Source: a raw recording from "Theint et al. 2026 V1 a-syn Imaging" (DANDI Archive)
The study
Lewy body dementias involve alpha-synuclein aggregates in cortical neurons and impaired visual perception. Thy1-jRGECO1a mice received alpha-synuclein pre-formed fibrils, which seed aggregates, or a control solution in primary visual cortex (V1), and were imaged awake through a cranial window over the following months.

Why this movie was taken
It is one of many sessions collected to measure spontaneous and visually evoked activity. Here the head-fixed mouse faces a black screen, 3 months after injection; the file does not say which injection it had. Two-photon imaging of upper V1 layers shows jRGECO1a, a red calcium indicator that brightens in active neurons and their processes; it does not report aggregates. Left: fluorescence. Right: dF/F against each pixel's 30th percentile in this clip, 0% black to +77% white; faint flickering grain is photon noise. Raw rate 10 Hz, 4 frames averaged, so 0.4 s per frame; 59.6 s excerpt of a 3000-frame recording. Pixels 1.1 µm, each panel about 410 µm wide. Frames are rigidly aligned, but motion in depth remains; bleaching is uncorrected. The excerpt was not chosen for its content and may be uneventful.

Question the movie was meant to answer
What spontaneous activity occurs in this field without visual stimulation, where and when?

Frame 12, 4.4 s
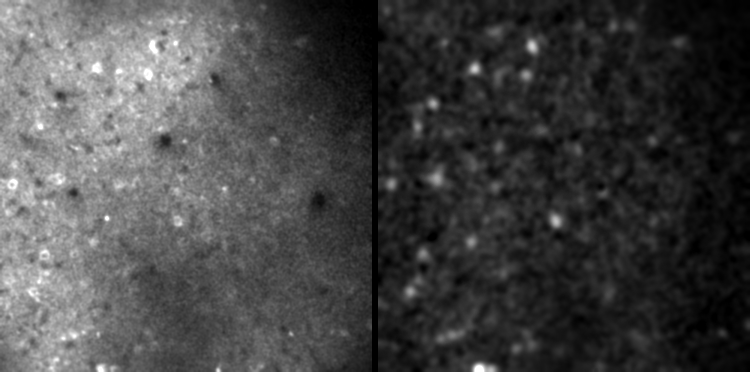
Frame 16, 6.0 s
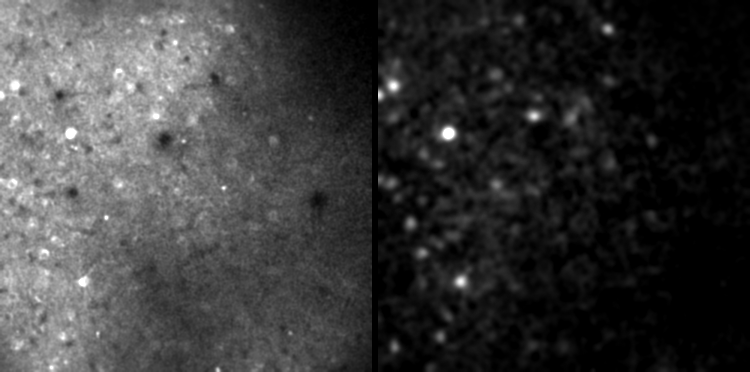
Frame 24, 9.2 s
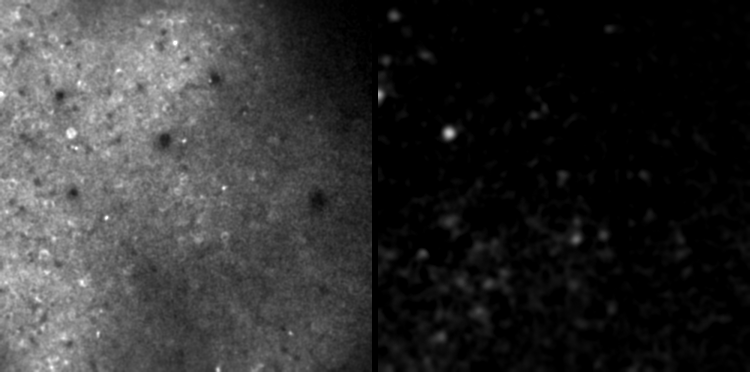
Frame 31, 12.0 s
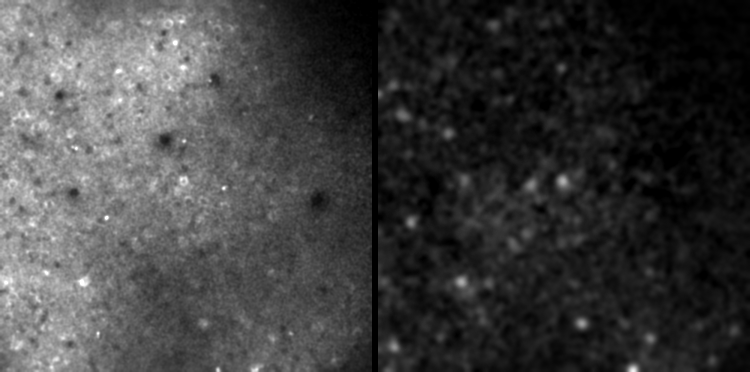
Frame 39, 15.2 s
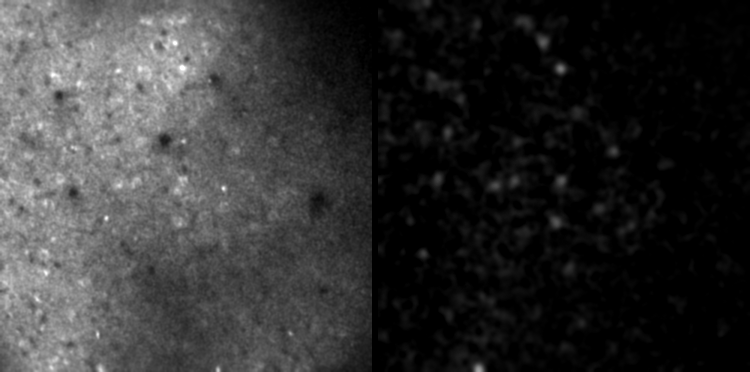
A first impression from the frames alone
The same four separated neurons appear together in two episodes about 37 s apart. Seen: these four somata are lit together at 4.4-4.8 s and again at 41.6-42.0 s, at matching positions, in varying brightness. The notes describe them separately and never link the two episodes. Other rises, such as 22.0 s, recruit largely different strong cells. Inference: this could be a recurring spontaneous ensemble, perhaps tied to a behavioural state. The simpler explanation is that these are the most active cells and coincide by chance, since several also light alone (upper-left at 9.2 s, another upper-left at 37.2 s). A shared depth offset in both episodes could also reveal the same cells.

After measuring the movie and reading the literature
Some of the same neurons fire together again
In one minute of imaging of one mouse facing a black screen, 14 of 274 detected visual-cortex neurons, including three or four that a viewer had noticed, were active at 4.8-5.2 s, at 39.6 s and at 41.6-42.0 s, more overlap than shuffling predicts, but both spells came with a slight shift of the image and their cause is untested.

The tests that would settle the cause could not be run: this file carries no running, whisker or pupil signal, no depth reference, and only 600 of 3000 raw frames were available. What follows concerns co-activation in one minute of one mouse.

Spontaneous V1 activity is patterned, and many cells follow movement or arousal. Are four separated neurons that lit twice part of such a group, merely busy, or brought into focus together?

The joint firing is present, with corrected timing. All four exceed threshold together in 5 of 150 frames: 4.8 s, 39.2-39.6 s and 41.6-42.0 s. The 39.6 s bout was not among the stills, yet matches 4.8 s best. The burster is weak at 41.6 s. These are the four most active of 274 detected cells, so alone they prove little.

The population is stronger evidence. Of 34 cells active at 4.8 s, 17 return at 39.6 s and 15 at 41.6 s; shuffles keeping each cell's and each frame's total give about 4 and never above 11. Removing the four leaves 13 of 30 against a null maximum of 9. Circular shifts within the two epochs give 0 of 3000. Against this, half the cells do not return, the best cosine match in the clip is ordinary, and no single shuffle preserved cell rate, autocorrelation and frame totals together.

The reader's displacement refuter is partly met. Low-variability pixels in frames 1-17 and 97-107 share a deviation, and frames 13 and 97-100 are among the 15 most dimmed. But frame 102, dimmed like frame 13, has 0 of 14 core cells active, not 14; and frames 63-64, in ordinary focus, have 7 and 6, with overlap beyond chance outside both epochs. Depth alone therefore does not explain the firing, though it may alter amplitudes. Four-frame averaging means 'together' is within 0.4 s or more, not synchronous spikes.

A movement or arousal bout that shifts the brain and recruits these cells would explain both facts. That is inference, and it cannot be separated from an intrinsically generated ensemble.

The same cells could not be followed into other movies (0 of 2 registered). Recurrence as a class exceeded the stricter null in 2 of 5 and failed in 3 of 5. Nothing connects it to fibrils: the injection is unknown.

The source preprint could not be opened. Recurring spontaneous V1 ensembles are established (PMC8376248), as are axial shifts during running (PMC7318612). Nothing new in kind remains. A possible ordered 'prelude' before the core rests on two cases chosen afterwards. The finding is a credible ordinary instance of a known phenomenon.

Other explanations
1. Busy cells coinciding by chance, 8%. For: the four rank 1-4; maximum cosine ordinary. Against: 13 of the other 30 frame-13 cells return, null maximum 9.
2. Shared depth shift as main cause, 10%. For: both epochs share an inactive-pixel deviation; core activity correlates weakly with dimming (rho -0.26 specks, -0.21 holes). Against: displacement-matched frames 102-103 silent; partial recurrence at 63-64 in ordinary focus; rises followed by decays over about 1-5 s in cells such as the burster and ring. The sign and size of the shift are unknown, and an amplitude effect is not excluded. The speck deviation also persists into frames 18-50 (block correlation with the first epoch 0.81 falling to 0.55), so for specks part is slow drift; the hole deviation does not persist.
3. Nonspecific movement or arousal recruiting the same responsive cells. This is a cause of the co-activation, not an alternative to it, and cannot be separated here from an intrinsically generated ensemble.
4. Neuropil or global brightness, about 2%. Against: surround-subtracted traces retain it; the brightest frame, 56, shares 1 of 34.
5. Processing. Four-frame averaging and indicator decay merge sequential firing within 0.4 s or more, so 'together' means within that time, not synchronous spikes. A single plane excludes projection as a cause. The shared 30th-percentile baseline cannot make cells coincide by itself. The excerpt (600 of 3000 raw frames) was not chosen for content, but recurrence frequency cannot be judged from it. Rigid alignment leaves up to about 0.4-0.5 px per frame.

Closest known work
NEAREST, PMC8376248 (passages opened; Long-term stability of cortical ensembles). Same: awake mouse V1 layer 2/3, spontaneous co-active groups beyond shuffles, recurring within and across sessions; locomotion correlations of cells and ensembles analysed. Differs: GCaMP6, blue screen, three planes, measured running, no synuclein. What is left as new here: only that it is seen in this jRGECO1a recording; no new phenomenon.
PMC8643497 (passages opened): awake two-photon imaging after alpha-synuclein fibrils; whisking-associated pairwise correlations raised against circular shuffles, no difference when stationary. Differs: S1, striatal injection; no recurring-pattern analysis in the passages read.
PMC7318612 (passages opened): axial shifts of several microns in running mice alter apparent synaptic activity in V1; larger structures are less affected.
PMC5030095 (abstract only): locomotion modulation of V1 cell types, including in darkness.

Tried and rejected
Lateral motion as cause: mean residual shift <0.2 px per axis in both epochs, single frames up to about 0.4 px. The four-cell test alone (5 frames vs 0.31, p 0.004) is post hoc on the four most active cells and is not relied on. Maximum-cosine test: not significant. Its 99.5th percentile is above the null, but by circular shifts only, which do not hold frame totals. Cross-session tracking failed. No spatial cluster of core cells: median separation 187 px vs 182 random. Of 495 quartets of the 12 most active cells, 4.6% recur in two episodes >4 s apart (shuffle mean 0.3%), so co-recurrence among busy cells is raised but far from universal. Scripts in checks failed; the plot in a check failed after its numbers printed.

